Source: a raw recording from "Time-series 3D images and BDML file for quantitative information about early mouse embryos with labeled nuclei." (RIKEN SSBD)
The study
Fifteen ICR mouse embryos with fluorescent histone H2B were imaged in 3D every 10 min for about 3.5 days to develop a method for segmenting nuclei. Eleven carry H2B-mRFP1; four, imaged under different conditions, carry H2B-mCherry.

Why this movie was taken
It is one of the H2B-mRFP1 recordings in that collection, not chosen for a particular event. It shows one living preimplantation embryo (strain Jcl:MCH(ICR)) in culture, imaged from the pronuclear stage by confocal fluorescence with a 20x oil lens. No treatment is recorded. Grey is H2B-mRFP1, which marks chromatin (nuclei, mitotic chromosomes, polar-body chromatin); cell outlines are unlabelled. Single panel, 11 frames, 8 h 20 min apart, from 0 h to 83 h 20 min after imaging began; times are inferred from file numbers and time since fertilisation is unknown. Only every 50th time point is included, so whole divisions can fall between frames and single nuclei cannot be reliably followed. Each frame is a maximum projection of 51 planes 1.75 µm apart, so nuclei at different depths can overlap. Lightly smoothed and enlarged 4x to 0.2 µm per pixel; field 107 x 106 µm. Contrast is fixed (gamma 0.55, brightest spots clipped), without bleaching or drift correction.

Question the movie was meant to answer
How do the number, size, shape, brightness and arrangement of the labelled chromatin objects compare from one sampled time point to the next?

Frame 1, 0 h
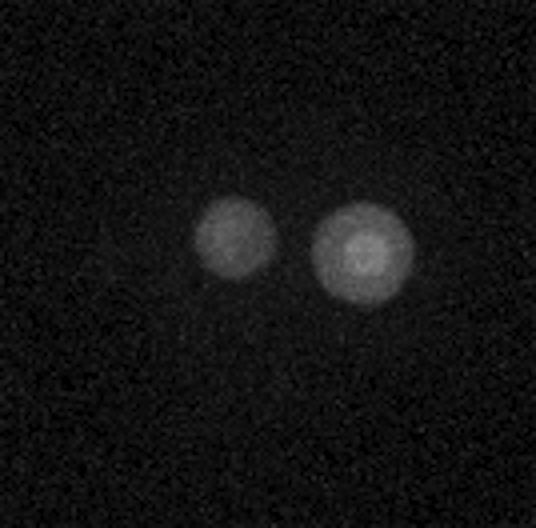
The system is a one-cell mouse embryo, in which egg and sperm genomes occupy separate pronuclei. In mouse zygotes generally, the pronuclei swell, replicate their DNA and move together, then their envelopes break down and both chromosome sets enter the first mitosis without forming a single fused nucleus. Cleavage then divides the large egg cytoplasm into smaller blastomeres with little overall growth, while control passes from maternal stores to the embryonic genome; compaction and blastocyst formation follow. H2B-mRFP1 enters nucleosomes, so the recording can test how chromatin objects multiply, shrink, condense and rearrange over about 3.5 days. It cannot show the cell membranes.

The embryo is now in interphase of the first cell cycle: its two pronuclei are round, smooth-edged and diffusely labelled, with no condensed chromosomes. They are about 16 and 20 µm across and remain about 8 µm apart, edge to edge, in projection. The larger is probably paternal, as is usual in mouse, but no parental marker confirms this. A brighter disc about 9 µm wide lies within its outline. Three other embryos of the collection show the same disc inside one pronucleus while a fainter polar body lies well away, so it is probably part of the pronucleus rather than an overlying polar body. Chromatin wrapped around a large nucleolus precursor body would give it, since heterochromatin forms rings there in mouse pronuclei (PMC7348780); free histone held in that body is also possible. The weak signal probably means that little H2B-mRFP1 has accumulated so far.

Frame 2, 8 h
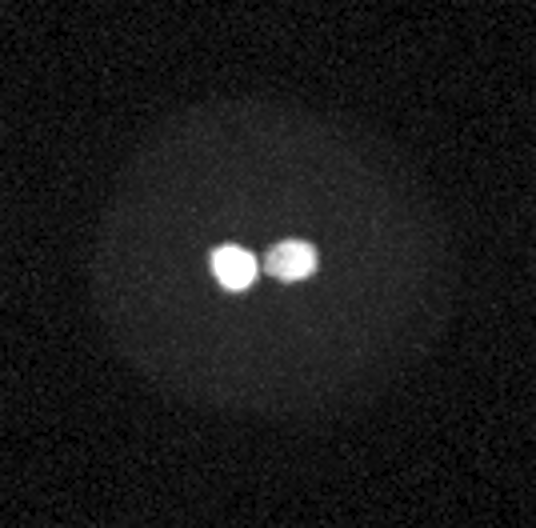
The zygote has left interphase and is probably finishing its first mitosis. Where two swollen, diffuse pronuclei lay, two compact H2B-mRFP1 masses about 10 by 9 µm now sit near the middle of the cell, roughly 12 µm apart centre to centre. Condensation concentrates the histone, and more H2B-mRFP1 has probably accumulated, although clipping prevents measurement of the amount.

The cytoplasm now carries a faint, even haze about 74 by 65 µm, slightly longer along the line joining the masses. This may be new H2B-mRFP1, or protein released as the pronuclear envelopes broke down. Its single rounded outline shows no furrow, so cleavage has probably not finished, although blastomeres stacked in depth could look the same.

The masses are most likely sister chromosome sets in late anaphase or telophase: they match in size and are compact, with no chromosome arms projecting. Another embryo of the collection, caught in prometaphase, instead shows one rosette of distinct chromosome arms about 25 by 19 µm. Neither mass looks like a flat plate, so the division axis is probably tilted in depth. The two parental sets still apart in prometaphase remain possible. Neither mass is likely to be a polar body, because polar bodies in the other embryos are far dimmer than mitotic chromatin.

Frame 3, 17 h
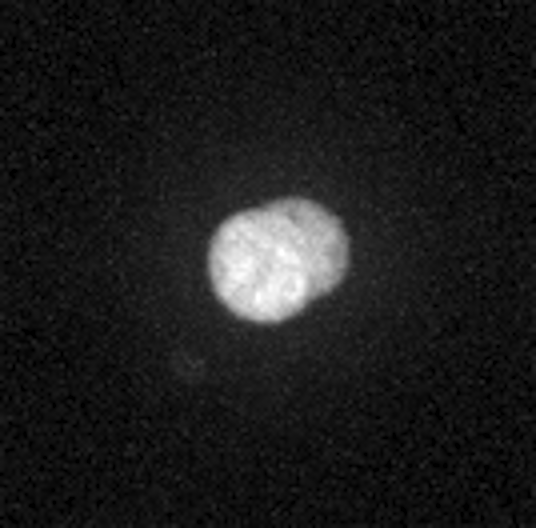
The embryo has probably completed the first division and is now a two-cell embryo in interphase. The chromatin has decondensed into two round, smooth-edged nuclei about 21 to 24 µm across. Their brighter foci probably mark heterochromatin, and a small ring in the brighter nucleus may be chromatin around a nucleolus precursor body. The nuclei overlap in projection, their centres only about 6 µm apart, so the blastomeres probably lie one above the other. Where it is not overlapped, the dimmer nucleus has about 0.6 of the brightness of the other, which depth may explain. Membranes are invisible, so cleavage is inferred.

Lower signal per area than in the condensed masses fits histone spread through larger nuclei. Summed over the projection, however, the signal is about five times that at 0 h, so H2B-mRFP1 has been accumulating. The cytoplasmic haze has faded, probably because nuclei imported free H2B-mRFP1, although degradation or bleaching could contribute. In mouse generally, the second cycle is long and includes major activation of the embryonic genome, which this marker does not report.

A faint 6 to 7 µm patch near the periphery may be polar-body chromatin.

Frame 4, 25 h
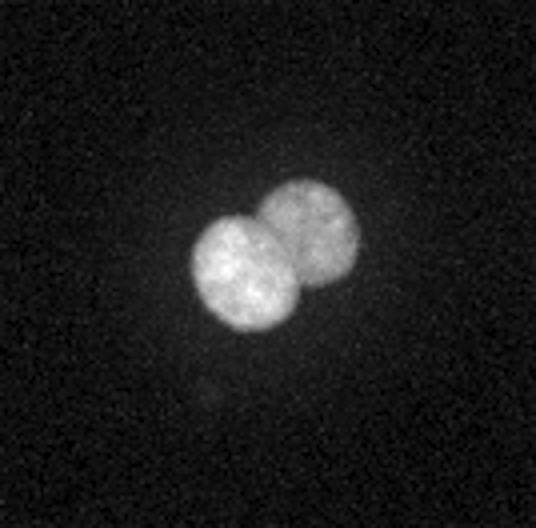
The embryo is still at the two-cell stage, and both blastomeres remain in interphase: two smooth-edged, decondensed nuclei persist, about 21 to 24 µm across, with no condensed chromosomes. A second division would have produced more nuclei, so at least 8 h 20 min have passed without one. In mouse two-cell embryos generally, S phase is followed by a long G2 of 12 hours or more. These nuclei may be in that G2, but H2B-mRFP1 does not report replication.

The nuclear centres now lie about 13 µm apart in projection, up from about 6 µm. The embryo probably rotated or tilted within its zona, turning the stacked pair more side-on, although nuclear migration could contribute.

One nucleus remains dimmer, at about 0.6 of the brightness of the other. Measured where the two do not overlap, neither has lost signal since 17 h, so its dimness is a steady difference, probably of depth, and no evidence that the blastomeres are diverging. The summed signal has also barely changed, so net accumulation of H2B-mRFP1 has nearly stopped or is balanced by losses. The small ring is no longer distinct, while the possible polar-body patch persists, only slightly fainter.

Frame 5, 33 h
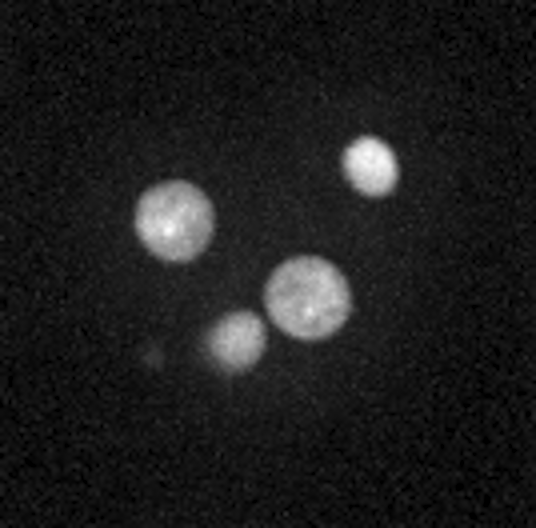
The embryo has reached the four-cell stage: both blastomeres have divided since 25 h, as four separate, smooth-edged interphase nuclei have replaced two. The mitoses themselves fell between frames.

The divisions were probably asynchronous. Two nuclei are about 16 to 17 µm across, with bright foci that probably mark heterochromatin. The other two are only 11 to 12.5 µm. Nuclei swell after mitosis as they import protein and decondense chromatin, so the small pair may be sisters from the blastomere that divided later. Their wide separation, about 44 µm in projection, is compatible with this, but lineage cannot be traced. One small nucleus is much brighter, as expected for compact chromatin; the other is dimmer and blurred, probably because it lies deeper.

Even the largest nuclei are smaller than at 25 h, consistent with nuclei shrinking as cleavage partitions the cytoplasm, though incomplete swelling could contribute. The faint peripheral patch persists, probably polar-body chromatin.

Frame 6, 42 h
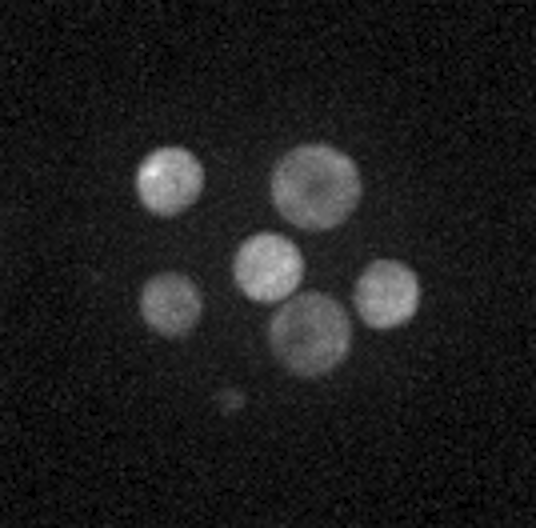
The embryo is probably partway through its third round of cleavage, at a six-cell stage: two of the four blastomeres appear to have divided since 33 h, while two have not. Six smooth-edged interphase nuclei are now resolved, four about 12.5 to 14 µm across and two about 16.5 to 18 µm. Their mitoses fell between frames.

The simplest reading is that the two larger nuclei at 33 h belonged to the earlier pair and have produced the four smaller ones. The small, recently formed pair has then swollen as its four-cell interphase progressed. This supports the earlier suggestion of asynchronous division, although lineage remains untraced and a hidden nucleus is possible.

The large nuclei are also the dimmest, as expected if H2B-mRFP1 is spread through more nuclear volume; depth or bleaching could contribute. A darker centre in one may be a nucleolar region poor in chromatin. The faint peripheral patch, probably polar-body chromatin, now lies elsewhere, so the embryo has probably rotated.

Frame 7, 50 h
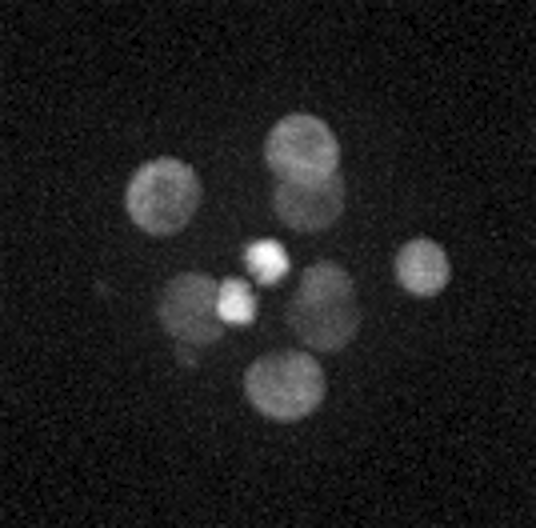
The embryo has probably passed the eight-cell stage and begun its fourth round of cleavage. Ten chromatin objects are now resolved, against six at 42 h. The two large four-cell-stage nuclei have been lost, so those blastomeres have probably divided, giving eight cells. Six swollen interphase nuclei, mostly about 14 to 16 µm across, would then belong to eight-cell blastomeres.

Two intense, irregular masses about 8 to 9.5 µm across lie roughly 10 µm apart, and their matching size and condensation suggest sister chromosome sets in late anaphase or telophase. Two separate blastomeres in mitosis would also fit; pyknosis is less likely but not excluded. Two smooth nuclei only about 11 µm across may be slightly older sisters, already decondensing. The blastomeres are therefore still dividing asynchronously, perhaps led by the earlier-dividing half, though lineage is untraced.

The dimmest nuclei overlap others and probably lie deeper. In mouse, compaction usually starts at the eight-cell stage, but unlabelled membranes leave it untested here.

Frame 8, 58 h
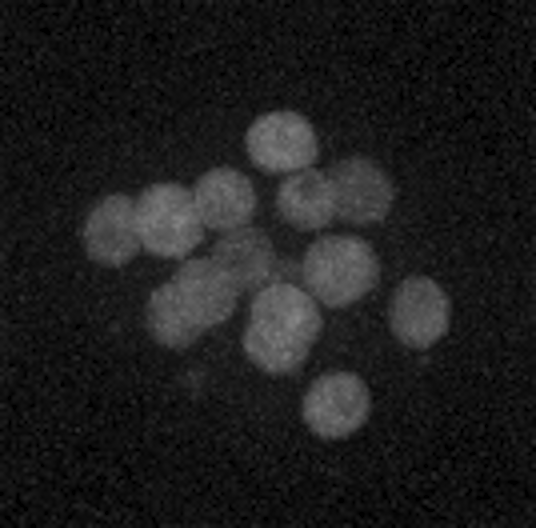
The embryo has probably nearly finished its fourth round of cleavage and is now at or close to the 16-cell stage. About 14 smooth-edged interphase nuclei can be resolved, against ten chromatin objects at 50 h. A faint area between central nuclei may be another, and overlap could hide more, so a few blastomeres may still be undivided.

The two condensed masses are gone and no fragments are evident. This favours the mitotic reading at 50 h over pyknosis, with both sets decondensing into ordinary nuclei. No chromosomes are condensed now, so any divisions since 50 h fell between frames.

Most nuclei are about 12 to 15 µm across, slightly smaller than the swollen eight-cell nuclei, as expected with continued cleavage. Their signal is lower and more even, probably because each division shares out H2B-mRFP1 faster than it is replaced; bleaching could contribute.

In mouse, divisions at this stage usually place the first cells inside the embryo, but central nuclei in a projection may simply lie above or below others.

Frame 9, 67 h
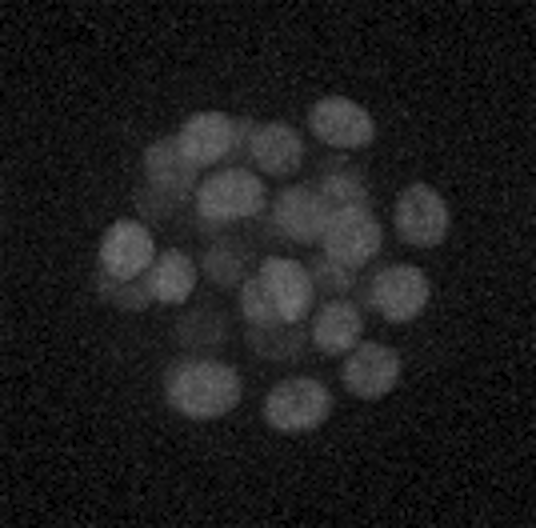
The embryo is probably in its fifth round of cleavage, between the 16- and 32-cell stages. About 25 smooth-edged interphase nuclei can be discerned, against about 14 at 58 h, though several are faint or overlapping and the count is approximate. None holds condensed chromosomes, so the mitoses again fell between frames.

Many nuclei are now about 10 to 12 µm across, while a few reach 13 to 15 µm along their long axis; the larger ones may belong to blastomeres that have not yet divided. The nuclei occupy much the same width as before, about 70 µm, so cleavage is still partitioning the embryo rather than enlarging it. Lower signal fits further sharing of H2B-mRFP1, with depth and bleaching contributing.

Several peripheral nuclei are oval, with long axes along the embryo's edge. Their cells may be flattening into an outer epithelium, the future trophectoderm. In mouse, cavitation usually begins around the 32-cell stage, but no clear nucleus-free cavity is visible yet.

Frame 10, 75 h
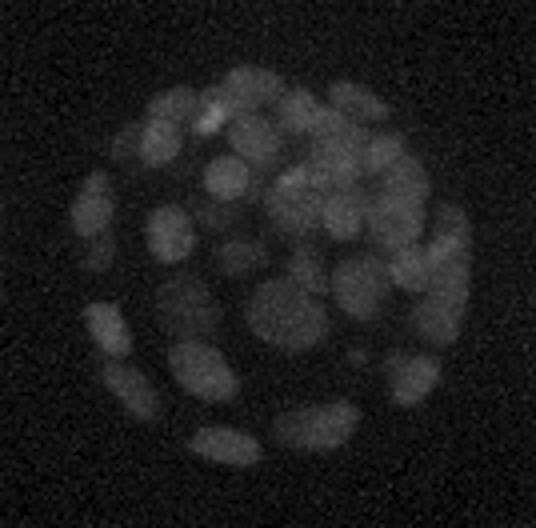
The embryo has probably become an early blastocyst, with fluid accumulating inside it. The nuclei now span about 80 µm, up from about 70 µm, the first clear enlargement. They crowd toward one side, while the opposite side is sparse and bordered by flattened nuclei, some about 14 by 8 µm, lying along the edge. In mouse generally, trophectoderm pumps ions inward and water follows, stretching the outer cells and leaving the inner cell mass at one pole. The crowded side probably contains that mass plus overlying trophectoderm. Large, dim nuclei, up to about 16 µm, over the sparse region may be flattened trophectoderm nuclei seen face-on. The cavity itself and cell fate are unlabelled.

Roughly 35 nuclei can be discerned, against about 25, so division has continued despite uncertain overlap. One intense bar, about 7 by 3.5 µm, may be a metaphase plate seen edge-on, though pyknotic chromatin would also fit. A faint 4 µm object may be a fragment or polar-body chromatin.

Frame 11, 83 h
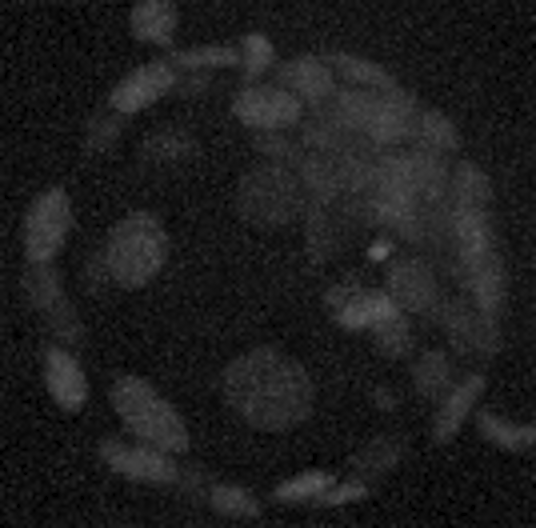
The blastocyst is expanding as fluid fills its cavity: its main ring of nuclei now spans about 96 µm, up from about 80 µm, implying roughly 1.7 times the volume if it is nearly spherical. A broad area almost free of nuclei has opened, strengthening the cavity reading at 75 h. Around it, probable trophectoderm nuclei have flattened into bars, one about 13 by 4 µm, while one seen face-on is about 18 µm wide, as expected if fluid pressure stretches their cells. The crowded side, probably inner cell mass plus overlying trophectoderm, has dimmed and overlaps too much for a reliable count.

The intense bar is gone, which fits completed mitosis but does not prove it. A compact 4 to 5 µm object beside the crowd is probably pyknotic chromatin; cell death is common in mouse inner cell masses.

Two nuclei lie outside the ring at the field's edge. They may belong to cells herniating through the zona, excluded cells or neighbouring embryos.

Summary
The embryo partitions a large egg cytoplasm into smaller cells, then probably builds a fluid-filled epithelium. H2B-mRFP1 follows chromatin only; cell boundaries, fluid and fate are inferred. At 0 h two pronuclei lay apart in interphase. Two matching compact masses at 8 h indicated the first mitosis, most likely sister sets in late anaphase or telophase, although separate parental sets in prometaphase are not excluded. Two decondensed nuclei at 17 and 25 h marked a long two-cell interphase. Four nuclei followed at 33 h, six at 42 h, ten chromatin objects at 50 h (probably an eight-cell embryo already dividing further), about 14 nuclei at 58 h and 25 at 67 h. Nuclei shrank while the embryo hardly grew, as expected of cleavage. By 75 h roughly 35 nuclei crowded toward one side and the embryo had begun to widen. At 83 h flattened nuclei surrounded a broad nucleus-poor space, as expected when trophectoderm pumps fluid into a cavity and the inner cell mass stays at one pole.

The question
The movie answers partly. Number rose clearly from two to about 14 by 58 h, then only approximately to 35 at 75 h; overlap prevented a reliable count at 83 h. Typical interphase diameter fell from 21–24 µm (25 h) to 10–12 µm (67 h), with swelling within each cycle. Shape changed from round to irregular and compact at 8 h and for one pair at 50 h, then to oval (67 h) and flattened (75–83 h). Summed over the projection, brightness rose about fivefold from 0 h to 17–25 h, then fell to about a third of that by 83 h; three other embryos of the collection followed the same course. The early rise is too large for decondensation alone and fits accumulating H2B-mRFP1, but depth, overlap, clipping and bleaching prevent reading the later fall as histone amount. Arrangement went from a central pair to a cluster, then a ring with one crowded side.

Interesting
1. Two halves may cycle out of step. Two nuclear size classes at 33 h and 42 h, then mixed stages at 50 h, suggest that one two-cell blastomere's descendants kept a lead. Asynchrony is likely; its inheritance is a guess. Tracking the original 10 min stacks would test it, and whether the leading half contributes more inner cells.

2. One probable trophectoderm nucleus is about 18 µm wide at 83 h, reversing the shrinkage. Flattening alone could explain this: a disc 18 µm wide and 4 µm thick has about the volume of a 12–13 µm sphere. Early endoreduplication is possible but less likely. Measuring 3D nuclear volume and DNA content would separate them.

3. Two nuclei lie outside the ring at 83 h. They could mark cells herniating through the zona, excluded cells or neighbouring embryos; confidence is low. Tracking them backward, with transmitted light or a membrane marker, would decide.

